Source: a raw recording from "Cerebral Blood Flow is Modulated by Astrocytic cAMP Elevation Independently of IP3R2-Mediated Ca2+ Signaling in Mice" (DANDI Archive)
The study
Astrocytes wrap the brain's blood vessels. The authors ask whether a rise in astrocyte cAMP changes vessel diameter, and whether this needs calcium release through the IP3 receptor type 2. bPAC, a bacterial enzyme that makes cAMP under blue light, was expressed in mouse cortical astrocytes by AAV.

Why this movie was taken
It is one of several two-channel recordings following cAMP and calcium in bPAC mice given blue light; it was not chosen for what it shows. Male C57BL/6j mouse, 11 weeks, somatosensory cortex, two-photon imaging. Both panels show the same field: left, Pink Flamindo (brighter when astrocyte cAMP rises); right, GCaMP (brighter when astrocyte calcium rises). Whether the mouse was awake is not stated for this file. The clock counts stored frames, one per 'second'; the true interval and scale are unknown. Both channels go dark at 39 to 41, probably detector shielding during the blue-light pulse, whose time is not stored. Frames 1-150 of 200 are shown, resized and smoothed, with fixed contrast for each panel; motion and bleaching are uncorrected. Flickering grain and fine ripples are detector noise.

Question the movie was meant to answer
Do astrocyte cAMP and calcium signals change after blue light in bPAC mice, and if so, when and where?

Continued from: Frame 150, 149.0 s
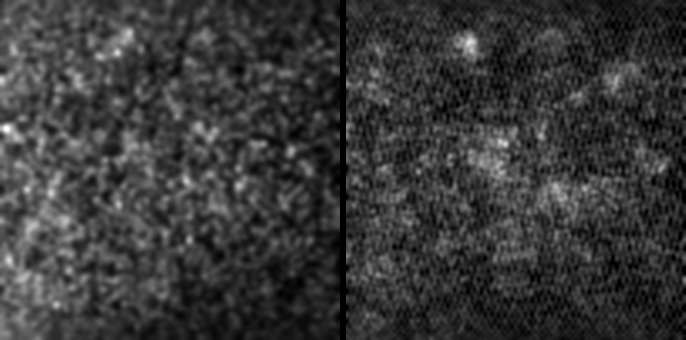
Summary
Astrocyte cAMP reflects the balance between cyclases and phosphodiesterases. Astrocyte calcium depends on store release, membrane entry and pumping. bPAC adds a light-driven source of cAMP that needs no receptor.

From 0 to 38 s the astrocytes were at rest, with GCaMP steady in a few cells and Pink Flamindo dim. Neither signal could be read at 39–40 s. Averaged over the field, GCaMP was about 58% above rest at 41 s and peaked at about 94% at 42 s, when the upper astrocyte and several outlying cells joined the central cluster and its star-shaped neighbour. It fell from 43 s and was at rest by about 47 s, with no second rise or wave to 149 s. Pink Flamindo rose about 17% and then 25% over the same two frames, peaked at most of the same cells, fell a little more slowly and was back at its pre-light level by about 49 s. The diffuse glow seen later was no brighter than before the light. From about 138 s both channels dimmed together, which fits a focus or optical change or bleaching better than signalling.

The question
Partly. Calcium clearly rose after the presumed light gap: compare 0–38 s with 41–42 s. It rose in cells already faintly visible, which kept their places, so refocusing is unlikely to be the main cause. Four other recordings from bPAC mice, one of them from this mouse, also show a brief calcium rise after the gap. cAMP is uncertain. Pink Flamindo rose by about a fifth of the GCaMP change, cell by cell, and the ratio was similar in the other recordings; in one where calcium peaked only six frames after the gap, Pink Flamindo peaked in the same frame. Bleed-through therefore probably explains most of its fast peak. A small excess at about 44–48 s could be cAMP, but it is absent in the other recording from this mouse. Photoactivation is a weaker explanation, because blue light alone changed Pink Flamindo little in cultured cells (PMC5544736). Both onsets fall in the gap, so their order is unknown. One control recording showed no clear astrocyte calcium rise after the pulse, but it used a different indicator, microscope and anaesthesia. The movie cannot show that bPAC caused the rise, that IP3 receptor type 2 was involved, or that any vessel changed diameter.

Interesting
1. Astrocytes responded at different times: the star-shaped cell had roughly doubled by 41 s, the upper cell rose clearly only at 42 s and by less, and an outlying cell opposite it peaked at 43 s and kept most of its rise at 45 s. bPAC level, calcium stores or coupling between cells could differ. I am fairly sure of the difference but not its cause. Measure bPAC per cell by staining, image faster in volumes, and block gap junctions.

2. Pink Flamindo fell more slowly than GCaMP, holding about a third of its peak rise at 45 s when GCaMP held about a tenth. cAMP may briefly outlast calcium, whose release could end through IP3 receptor inactivation or store depletion. My confidence is low. Use mice with GCaMP and no Pink Flamindo to measure bleed-through, bPAC-free and cAMP-insensitive indicator controls, then block phosphodiesterases.

3. The calcium rise could be bPAC's doing or a response to the light itself, since in other work a startle raised astrocyte calcium through noradrenaline without detectable cAMP (PMC6981284). PKA can strengthen release through IP3 receptor type 2 (PMC5471599), so both routes could end at the same channel. Blue light in matched mice without bPAC, an alpha1-receptor blocker, and mice lacking IP3 receptor type 2 would separate these.

